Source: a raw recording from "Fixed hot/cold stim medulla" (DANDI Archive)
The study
Live zebrafish larvae are imaged by two-photon microscopy while the water flowing past them is warmed and cooled, to ask how medulla neurons represent hot and cold. Hindbrain planes were recorded one after another, each during its own run of the same roughly 18 min sequence.

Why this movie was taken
It is one of many recordings, plane index 9 of fish 71 (6 days post fertilisation, nac -/-; Elavl3-H2B:GCaMP6s), not chosen for what it shows. The indicator is in neuronal nuclei; each small spot is a nucleus, brighter when its neuron is active. One grey panel, aimed at the medulla; neighbouring regions may be included. Clip 0-1068 s, 171 frames, each a 6.3 s average (15 raw frames), so faster events are blurred. Pixels 0.893 µm; light smoothing, fixed contrast, no motion or bleaching correction; speckle is noise, focus may drift, and the view may be rotated or mirrored. Approximate temperatures: 25.1 °C to 41 s; 21.6 by 90 s; 24.5 by 120 s; 28.3 by 175 s; 31.7 by 237 s; 30.5 at 337 s; 21.6 by 434 s; 20.0 by 509 s; 24.0 by 562 s; 29.4 by 669 s; 30.5 at 709-767 s; 26.5 by 824 s; 20.2 at 972-992 s; 26.0 by 1018 s.

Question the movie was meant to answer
Does the fluorescence of nuclei in this plane change with water temperature, and if so where and when?

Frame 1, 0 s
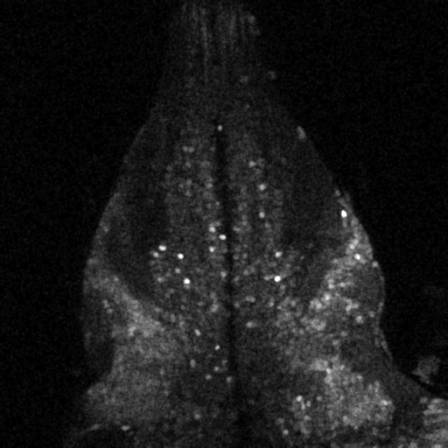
The larva's hindbrain is holding a resting pattern at about 25 °C, before the first cooling: a sparse set of neurons has high calcium while most nuclei are dim. The brain tapers to what is probably the caudal medulla and spinal cord, where streaks run lengthwise, and widens toward the rostral hindbrain, probably including cerebellum. Columns of neuronal nuclei flank the dark midline, and the dark lateral zones are probably neuropil, which holds axons and dendrites but few nuclei to carry the H2B-tethered GCaMP6s.

When a neuron fires, calcium entering its soma spreads into the nucleus and brightens GCaMP6s. This signal is slow, so it reports sustained activity better than single spikes. In other larval zebrafish work, trigeminal sensory neurons carry skin temperature into the hindbrain, where some neurons follow heating, others cooling, and others the rate of change. The coming temperature swings test whether such cells lie in this plane.

The brightest nuclei are scattered beside the midline and in mid-medulla on both sides. They may be tonically active or simply express more indicator; one frame cannot tell. The denser lateral and rostral populations glow more on one side, which could reflect a tilted plane as much as activity.

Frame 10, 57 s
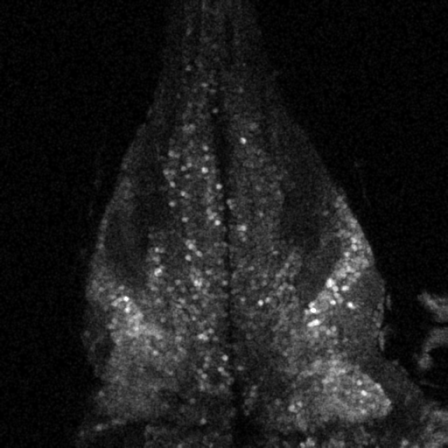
Neurons on one side of the medulla, opposite the brighter lateral band, are firing together again as cooling begins, but this is not yet a cold response. Many nuclei beside the midline there are brighter, including a small rostral cluster, while their counterparts across the midline change less. A similar one-sided rise appeared at 25 s, with the water still at 25.1 °C, and had partly faded by 38 s. Recurrent, lateralised activity at constant temperature suggests an internally driven circuit. In other larval zebrafish work, hindbrain populations alternate sides and bias turning; that is a guess here, since behaviour is not shown.

The bright lateral band was established by 13 s, and nuclei in the opposite band brightened by 38 s, so neither needed cooling to start.

Correction: the 0 s nuclei are a poor baseline, because tissue outlines and surrounding structures changed by 13 s, suggesting a shift in depth; much of the apparent change since then is different cells entering the plane.

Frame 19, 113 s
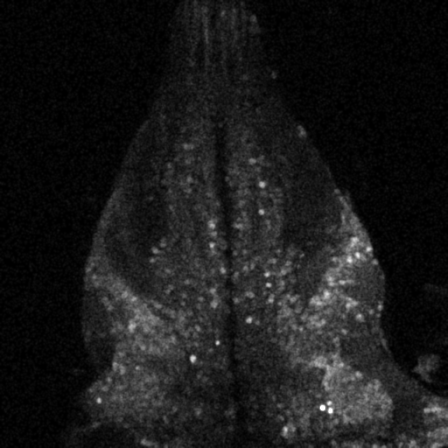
Neurons flanking the midline in mid-medulla became active as the water cooled, and a wider burst on both sides joined them near the 21.6 °C low. Two small clusters, one on each side of the midline, brightened gradually from about 57 s (24 °C) to a peak at 88 to 94 s, following the fall in temperature; they are the first candidate cold response in this plane. Nuclei at the medial edge of the lateral neuropil and in both outer lateral bands instead jumped together at 88 s, within one 6 s average, held at 94 s and were still bright at 101 s, when a row along the caudal neuropil edge had joined on the side away from the bright band. The gradual rise fits input from cold-sensing skin afferents on both sides, probably relayed through trigeminal pathways. The abrupt one could equally be a swimming or arousal signal, and one cooling cannot separate them.

The one-sided medulla activity had mostly faded by 63 to 75 s while cooling continued, which further argues against cold driving it.

By 107 s, during rewarming, nearly everything looked dimmer, but the lengthwise streaks and the tissue beside the brain changed in the same step. The brain had probably shifted in depth, so this loss cannot be read as silencing.

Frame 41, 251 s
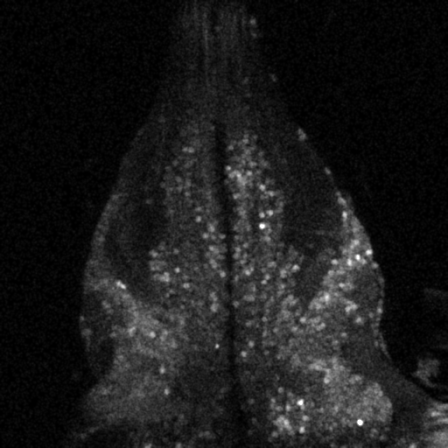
Caudal medulla neurons on one side are firing in repeated pulses as the water becomes hot, the first candidate heat response here. On the side of the brighter lateral band, nuclei beside the midline changed little up to 163 s, jumped at 176 s as the water reached 28.3 °C, fell back, and flared again at 195 and 207 s. They were strongest from 220 to 232 s, near 31 °C, roughly doubling their early brightness, and remain elevated at 251 s. The larger response in hotter water fits heat-driven input, but the pulses show intermittent firing rather than a steady readout of temperature.

The tissue view barely changed between 113 and 251 s, so drift is an unlikely cause. The contralateral column rises far less. In other larvae a turning circuit alternates sides within seconds, faster in warmer water (PMC10171858), so that alternation alone explains poorly a bias kept for over a minute. Lateralised input or a tilted plane is possible.

Correction: nuclei along the medial neuropil edge, which burst near the cold low, also brightened on both sides during several of these pulses, so their response is not cold-specific; arousal or swimming could explain both.

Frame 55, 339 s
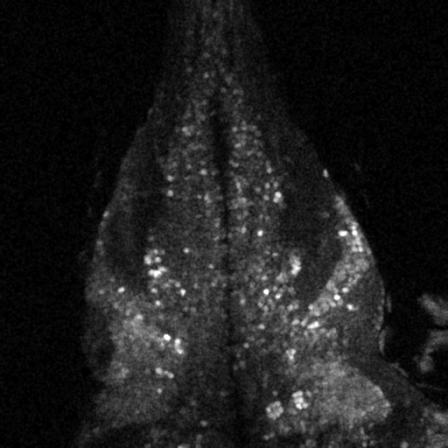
Neurons along the medial edge of the lateral neuropil are now active on both sides while the water stays hot, drifting only from about 31.7 to 30.5 °C. Roughly mirrored clusters became prominent at 270 s and stay so to 339 s, most strongly on the side away from the bright lateral band. Their appearance coincides with a depth shift between 258 and 270 s, so the onset itself cannot be dated. They are nevertheless clearly brighter than at 38 to 82 s, in a similar view at 25 to 22 °C, which favours heat drive on top of the shared arousal or motor-related input suggested earlier.

The caudal neurons on the bright-band side still fluctuate above their counterparts after the shift, less strongly than at their peak. Different cells are now in view, so the decline could be adaptation or simply sampling.

Ring-like groups of nuclei emerging rostrally, a compact rostral cluster that appears beside them by 333 s, and caudal nuclei newly visible at 339 s suggest that the plane is shifting again as the water begins to cool.

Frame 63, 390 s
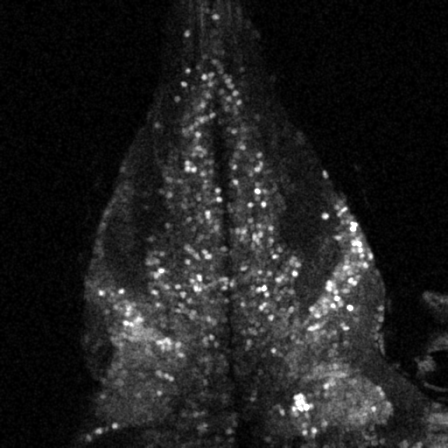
Both lateral bands gain activity as the water cools from about 30.5 to 26 °C, while a changing view makes the rest of the medulla look newly active. Nuclei flanking the midline and at the caudal tip became visible from 346 s and spread to 377 s. Over the same period the caudal streaks faded, elongated caudal nuclei appeared, and the compact rostral cluster became very bright. This is therefore largely a depth shift that accompanies cooling, and single-cell recruitment cannot be claimed. The breadth cannot be compared with the first cooling, when the plane never reached this depth.

From 377 to 390 s the view hardly changes further, yet the lateral bands on both sides keep brightening, as do the paired clusters beside the midline. Starting while the water is still warm, these rises fit cells sensing falling temperature, or released from heat-driven inhibition, better than cells needing absolute cold; swimming or arousal remains possible.

The mirrored clusters along the medial neuropil edge moved oppositely, dimming between 358 and 383 s, apart from a few bright nuclei. That modestly favours heat drive for them, though the depth shift may contribute.

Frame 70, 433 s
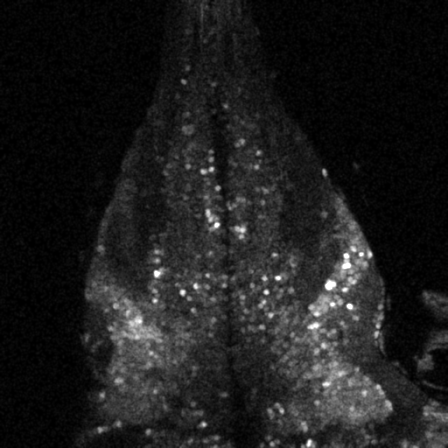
The paired clusters beside the midline in mid-medulla gain activity as the water cools from roughly 26 to 21.6 °C, while the wider population fades from view. The clusters strengthened from 390 s, were distinct by 415 s and remain bright at 433 s, in the same places where they rose during the first cooling. They began to strengthen while the view was still steady, so they are the better candidates for cold-related input. Both lateral bands also stay bright, peaking near 402 to 415 s and easing little by 433 s.

Nuclei flanking the midline and at the caudal tip peaked at 402 s, dropped by 408 s and kept fading to 433 s, most completely in the caudal medulla. The compact rostral cluster dimmed over the same frames and was gone by 433 s, while caudal tissue changed. The plane is probably moving back out of the depth it entered at 346 to 377 s, so this loss cannot be read as adaptation or as the end of an arousal or swimming state.

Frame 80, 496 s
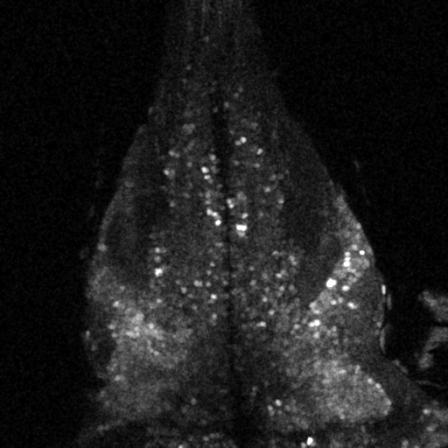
A small set of medulla neurons is sustaining activity in the cold, while a broader burst came and went around them. The paired clusters flanking the midline in mid-medulla stayed bright as the water eased from 21.6 toward 20 °C, and sharpened from 477 s, most clearly on the side of the bright lateral band. Persisting for about a minute strengthens the case that they track cold level, though slow GCaMP6s decay, a long internal state or a small focus shift could contribute; rewarming should test this.

The lateral band, especially its caudal end, and nuclei along the medial neuropil edge instead surged together by 452 s and fell back by 465 s. The temperature was barely changing, so this probably reflects a shared arousal or motor-related bout.

By 496 s many rostral nuclei have dimmed, but changed surrounding tissue suggests some depth drift.

Correction: the lateral band was already bright at 25 °C, so its persistence at 433 s was weak evidence for cold tuning.

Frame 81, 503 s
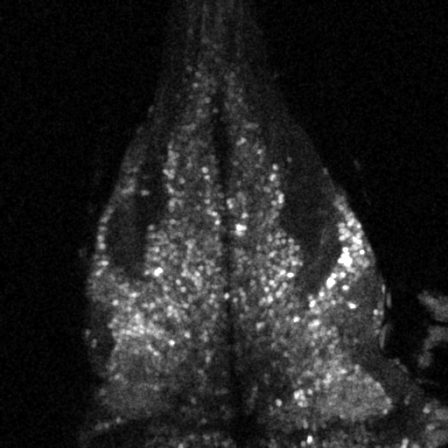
Neurons across most of the medulla fire together in a sudden burst, within about one 6 s average and with the water almost steady near 20 °C. Nuclei light up on both sides along the medial neuropil edge, in dense mid-medulla patches and near the caudal tip. Both outer lateral bands brighten too, most strongly the one that was already bright. A row along the caudal neuropil edge, away from the bright band, also joins, as it did in the burst at 88 to 101 s near the end of the first cooling. No temperature step matches so fast and widespread a rise, so a shared arousal signal or motor-related bout is the likeliest cause; cold could have triggered it, but behaviour is not shown.

The tissue outline and several bright landmark nuclei stay in place, so these cells were probably recruited rather than carried into the plane by drift. The paired clusters beside the midline hardly join: one side holds and the other dims briefly, which suggests they are driven separately and keeps them as cold-level candidates.

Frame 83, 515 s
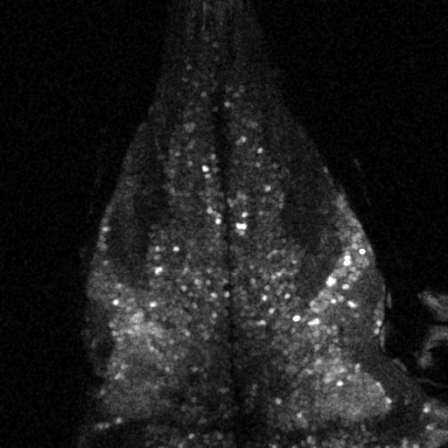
The burst is ending: neurons across the medulla fall back together while the water stays near its 20 °C low. Nuclei along the medial neuropil edge, in the mid-medulla patches and near the caudal tip are dimmer by 509 s and mostly near background by 515 s. Both outer lateral bands fade too, the brighter one most in its caudal part. A decline spread over about 12 s fits firing that stopped soon after 503 s, with slow GCaMP6s decay drawing it out. It resembles the surge at 452 s, so a recurring arousal or motor-related bout fits better than a temperature signal.

The paired clusters beside the midline stay bright, and a caudal nucleus on the side away from the bright band brightens again. This keeps them as cold-level candidates, possibly inhibited in part during the burst, though a small movement could mimic that dip. A few scattered nuclei also brighten as the rest fade. Rewarming has barely begun, so it does not yet test cold tuning.

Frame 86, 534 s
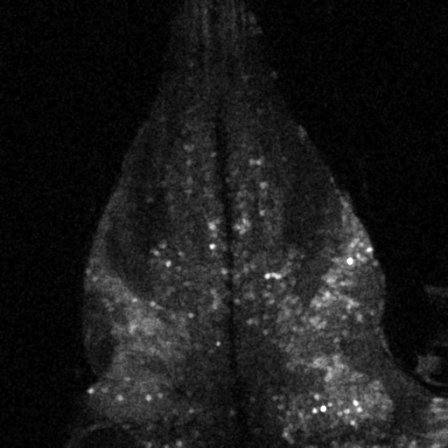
The rewarming test of the cold-level neurons has begun, but the brain is probably shifting in depth as the water rises from about 20 to 22 °C. The paired clusters beside the midline stayed bright at 521 s, kept fewer bright nuclei at 528 s and are mostly diffuse by 534 s. Cells losing cold drive would dim this way, but so would cells leaving the plane: lengthwise caudal streaks return, tissue beside the brain changes, and the lateral band loses landmark nuclei.

On the bright-band side of mid-medulla, one nucleus brightens at 521 s, a neighbour joins by 528 s and a short row is bright at 534 s. These could be warming-activated neurons, or new cells entering focus, as is likely for the rostral spots appearing on both sides.

The same tissue view appeared at 107 s, also early in a rewarming, and lasted until shortly after the water stopped warming near 240 s, although the water was then far hotter. The brain's depth therefore seems to follow the direction of temperature change more than its level, perhaps through slow expansion of the mount, and this can mimic tuning to warming or cooling.

Correction: this rewarming cannot cleanly test the paired clusters, as I had hoped at 496 s.

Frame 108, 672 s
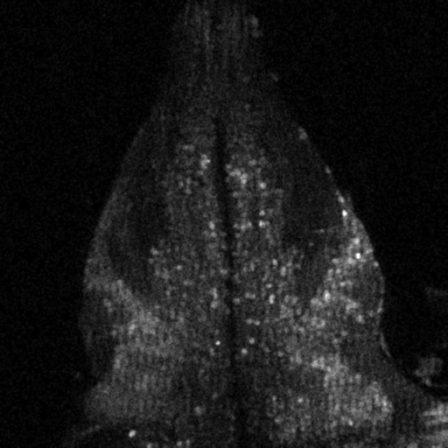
Caudal medulla neurons on the bright-band side are firing in pulses as the water passes about 28 °C, close to where the same group began in the first heating. They jump at 660 s, near 28.2 °C, and stay elevated through 672 s, in a tissue view that has hardly changed since 647 s. Their counterparts across the midline add only a few nuclei, some already bright at 597 to 647 s, so the response is again one-sided. The repeat at a matched depth and temperature strengthens the case for heat drive.

The bright nuclei beside the midline at 559 s are not the cold clusters: they occupy the positions of nuclei seen at 113 to 151 s, at the depth reached during warming. A view close to the cold one returned only at 616 to 641 s, near 25 °C. There the cluster on the bright-band side was much fainter than at 20 °C and its partner was almost dark. That fits waning cold drive. The brighter lateral band at 628 s belongs to the same depth change.

Correction: the 534 s row had faded by 559 s, so it shows no sustained warming response; the rostral spots came and went repeatedly, suggesting intermittent firing as well as drift.

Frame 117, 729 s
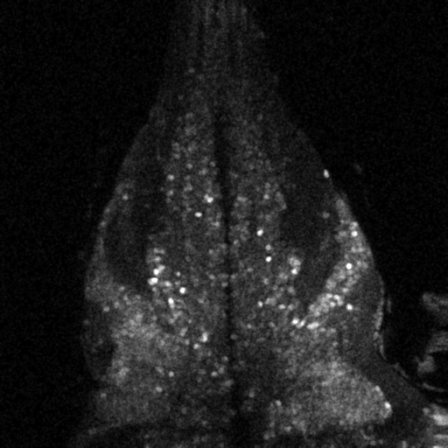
Neurons along the medial edge of the lateral neuropil become active again on both sides as the water reaches its hot plateau near 30.5 °C. Mirrored clusters brighten by 704 s within a broader rise flanking the midline, before the tissue view changes. That rise eases through 716 s, but the edge clusters retain bright nuclei and are prominent at 729 s, most strongly on the side away from the bright lateral band. This repeats the first hot plateau, so these neurons probably receive heat-driven input as well as the arousal or motor-related drive suggested by their bursts in the cold.

The one-sided caudal group flares again at 678 and 691 s and weakens by 704 to 710 s, with the water still hot and the view still nearly unchanged. Since drift does not explain this loss, it fits a transient or adapting warming response.

By 716 to 729 s the brain outline and neighbouring tissue have changed and the lateral band shows different, sharper nuclei. A depth shift after warming stops thus recurs, and could bring some of the same edge cells into sharper focus.

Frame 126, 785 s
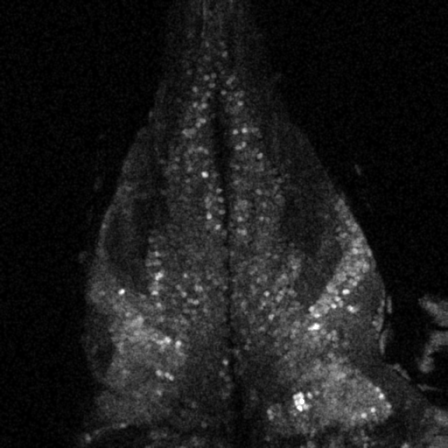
Medial-edge neurons fall quiet late on the hot plateau, and the brain is probably shifting in depth as the water starts to cool. The edge clusters stayed prominent through 754 s, then dimmed from 766 s, before appreciable cooling and in an almost unchanged view. Their activity therefore adapts or comes in bouts rather than simply following heat.

Nuclei flanking the midline in the caudal medulla are faintly visible at 779 s and form rows toward the spinal cord by 785 s, near 29 °C. A compact rostral cluster on the lateral-band side, possibly cerebellar, brightens sharply from 779 s at the same time. Both appeared together at 333 to 346 s as the plane moved at the start of the previous cooling, and the caudal tissue is changing again. Their return is better explained by cells entering the plane than by sensitivity to falling temperature, although real activity may add to it.

During the plateau, nuclei beside the midline brightened on the lateral-band side at 741 s, then on the opposite side by 760 to 766 s, consistent with a lateralised internal circuit.

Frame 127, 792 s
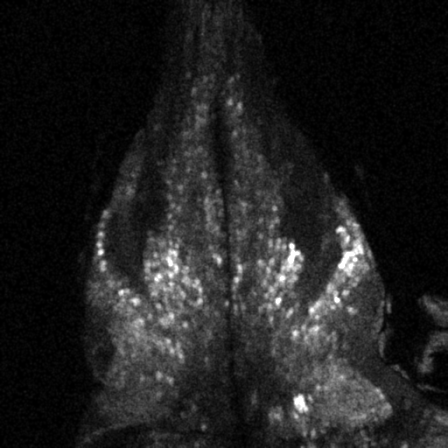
Neurons along the medial edge of the lateral neuropil fire in another abrupt burst, within about one 6 s average, while the water cools only slightly, to about 28.7 °C. Dense mirrored clusters light up in mid-medulla with a few nuclei beside the midline. Both outer lateral bands join, including a row of nuclei on the usually dimmer side. The burst closely resembles the one at 503 s near 20 °C, so these cells do not need absolute cold. A shared arousal or motor-related bout fits best, though the onset of cooling may have triggered it. Many nuclei look stretched lengthwise, suggesting the larva moved, as it might when swimming. The stable outline and bands make drift alone unlikely.

The compact rostral cluster stays bright without spreading, so it is probably driven separately.

The caudal rows from 785 s look blurred here but are about as bright as before; the blur is probably motion and says little about their activity.

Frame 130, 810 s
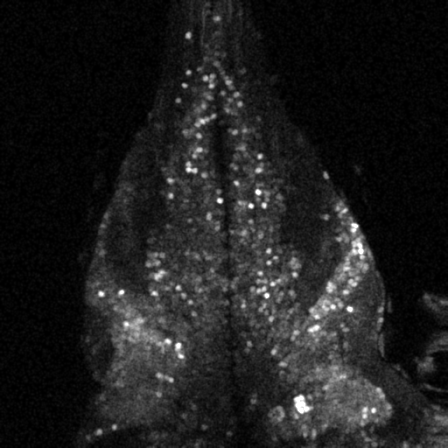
The burst along the medial neuropil edge dies away while a familiar set of caudal medulla neurons comes into view, as the water cools from about 28.7 to 27.5 °C. The medial-edge clusters dim progressively, leaving scattered bright nuclei, and the row in the usually dimmer lateral band is back to baseline by 810 s. That decay fits brief firing followed by slow GCaMP6s clearance.

Caudal nuclei flanking the midline stand out from 798 s, and by 810 s many bright ones reach toward the spinal cord. They arrive together with the elongated caudal nuclei and the tissue pattern last seen at 364 to 402 s, and the view now closely matches that earlier one. The brain has probably returned to the depth it reached in the previous cooling, so the match says little about sensitivity to falling temperature. These neurons carry strong signal in both coolings, but whether they were silent before entering the plane is unknown.

The compact rostral cluster stays bright, and a few nuclei brighten near it, in what is probably cerebellum.

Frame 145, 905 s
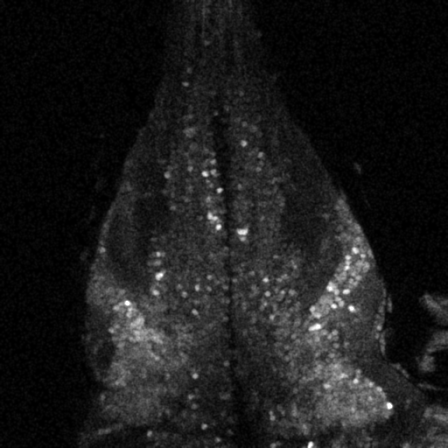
Small paired clusters beside the midline in mid-medulla are becoming active again as the water cools from about 27.5 to roughly 24 °C, repeating both earlier coolings. The cluster away from the bright lateral band stands out by 854 s, near 26 °C; its counterpart strengthens through 873 to 892 s, and both are bright at 905 s. They began while the tissue view was steady, from about 810 to 886 s, so depth drift alone is unlikely. The repeat strengthens their candidacy for cold-related input, although falling temperature could recruit them before absolute cold sustains them.

The caudal nuclei flanking the midline were bright through 842 s, dimmed moderately by 886 s while the view held, and were mostly gone by 892 to 898 s. The compact rostral cluster followed the same course and caudal tissue then changed, so the final loss is probably a depth shift, as at 408 to 433 s, whereas the earlier fading may be real waning. Medial-edge and mid-medulla nuclei faded more gradually.

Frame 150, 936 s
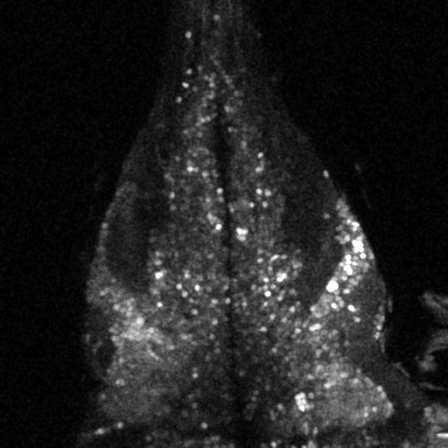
Medulla neurons on both sides and the bright lateral band are gaining activity as the water cools from about 24 to 22 °C. Mid-medulla nuclei brighten together at 917 s, and those nearest the neuropil on the bright-band side keep strengthening to 936 s. The lateral band builds over the same 20 s, most clearly toward its caudal end, by roughly two fifths; its counterpart across the brain rises much less. This slower, lopsided rise differs from the abrupt bilateral bursts, so cold-related input is plausible, although a lateralised internal state could produce it.

The paired clusters beside the midline strengthen further, as expected if cold drives them.

Caudal nuclei and the compact rostral cluster return together at 917 s, weaken by 930 s and return at 936 s. This flicker supports small depth shifts, which probably add to the apparent recruitment. The lateral band, however, is brighter at 936 s than at the same depth around 850 to 880 s, near 25.5 °C, so its gain is not drift alone.

Correction: the lateral bands and medial-edge neurons also rose near 21 to 23 °C in both earlier coolings, so my purely arousal or motor reading of the 452 s surge was probably too narrow.

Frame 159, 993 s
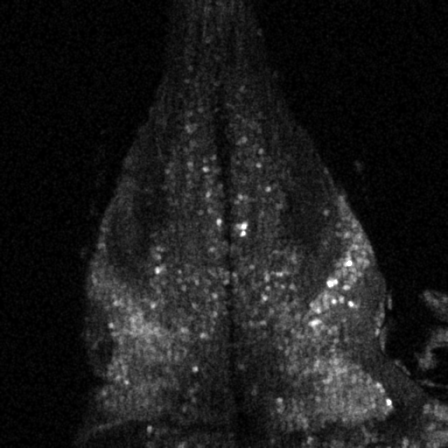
Neurons flanking the midline fire together along much of the medulla at 974 s, with the water steady near its 20.2 °C low, and are already easing by 980 s. The compact rostral cluster and familiar caudal nuclei return in the same view, so the plane has probably moved back to about its 936 s depth. Yet many more medulla nuclei are bright than at 936 s, on both sides, so real recruitment probably adds to the shift. With no matching temperature step, a shared arousal or motor-related bout is likeliest.

The paired midline clusters persist through these changes. At 993 s the one on the bright-band side still stands out, while its partner is reduced to about one bright nucleus. This supports sustained cold-related activity, most securely on that side. The wider dimming then comes with loss of the rostral cluster and altered caudal tissue, so it cannot be read as silencing.

Correction: the lateral band is no brighter at 974 s than at 936 s despite colder water, so its rise at 936 s was probably not simple cold-level coding.

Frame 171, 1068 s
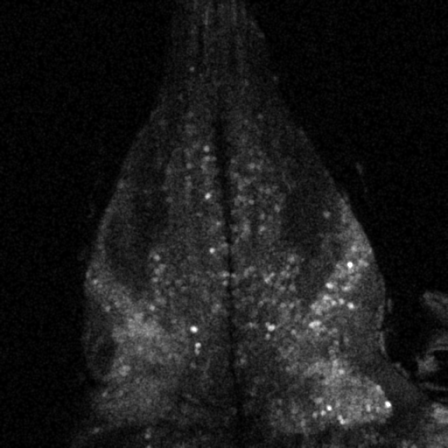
The paired midline clusters in mid-medulla have gone quiet after rewarming, the clearest test so far of their link to cold. At 993 s, near 20 °C, one was still strongly bright. By 1005 s it was diffuse, but the plane had shifted too, as in the earlier warmings: different lateral-band nuclei, and bright nuclei beside the midline that belong to this depth, were in view until about 1049 s. From 1055 s the familiar lateral-band nuclei, an isolated neuropil-edge nucleus and the rostral corner nucleus are back, yet both clusters remain dim at 1068 s, much as they were in the similar view at 616 to 641 s near 25 °C. Loss of cold drive therefore fits better than drift alone, although changed caudal streaks show the match is imperfect.

A few nuclei, such as a rostral one beside the midline opposite the bright band, become very bright from 1055 s; warming or intermittent firing could explain them. Elsewhere, drift and shared bouts leave temperature tuning unresolved.

The plane returned close to its cold-water view about half a minute after warming stopped, with the water still at 26 °C. This again shows depth following recent temperature change rather than temperature itself.

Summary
Medulla neurons report firing as nuclear calcium, read slowly by GCaMP6s. In other larval zebrafish work, trigeminal afferents bring skin temperature to the hindbrain; here, thermal drive is mixed with shared bursts and with depth shifts locked to the stimulus.

The brain moved through the plane with the direction of temperature change, not its level: one view held while the water warmed (107-258, 534-609, 647-710, 999-1049 s) and another set in during strong cooling (364-420, 804-886 s, partly 917-942 s). Within those limits, paired clusters flanking the midline rose in all three coolings (57-101, 390-528, 854-993 s) and were dim in hot water and at 1068 s. Caudal neurons on one side fired in pulses in both heatings (176-251, 660-697 s). Clusters along the medial neuropil edge were active on both hot plateaus (270-339, 704-754 s), and both lateral bands were brighter in cooling and cold water. Edge neurons and lateral bands also burst abruptly together, most clearly at 88-101, 503 and 792 s; at 974 s the burst ran along much of the medulla.

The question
Yes for a few groups, with caution. The best-supported response is that of the paired midline clusters: in frames of similar depth they are brightest at 20-22 °C, intermediate near 25 °C and nearly dark at 30-32 °C. Next is the one-sided caudal heating response, which began near 28.2 °C both times without a change of view and faded on the second plateau before the view changed. A neighbouring plane of this larva showed the same one-sided caudal rise from about 175 s in the first heating. Medial-edge activity on the hot plateaus and lateral-band brightening in the cold also survive comparison at similar depth, less cleanly. Caudal recruitment as hot water cools (364-402, 798-873 s) is not secure, because those cells appear and vanish with the depth shift. The bursts show that large changes need no matching temperature step.

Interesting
1. Medial-edge neurons and both lateral bands burst together in cold and warm water. In neighbouring planes of the same larva, recorded in separate runs of the same protocol, similarly abrupt rises came at other points too (about 577 and 910 s in one, 603 and 1055 s in another), although several fell near a cold low. They are therefore not tightly locked to temperature. A motor or arousal signal is probable, and stretched nuclei at 792 s suggest movement. I am confident of the co-activation, not of its cause. Tail tracking with faster imaging, including at constant temperature, would test it.

2. The caudal heating response stayed on one side in both heatings, for over a minute in the first. In other larvae the turning circuit switches sides within seconds, faster in warmer water (PMC10171858), so that circuit alone is a poor explanation. Lateralised input or a tilted plane is possible. Briefer one-sided activity at 25 and 57 s, and a switch of sides between 741 and 766 s, fit an internal turning circuit better. Confidence is moderate for the one-sidedness and low for its cause. Volumetric imaging with tail and eye tracking would test it.

3. Because depth followed recent temperature change, drift here can pass for neurons tuned to warming or cooling rate. The compact rostral cluster, possibly cerebellar, shows the danger: it was already visible by 333 s in hot water, and it came and went with the caudal view. I am confident of the shift, not of its mechanism. A second, activity-independent nuclear label and a reference stack would separate the two; correcting such axial motion changed apparent tuning in mouse cortex (PMC7318612).

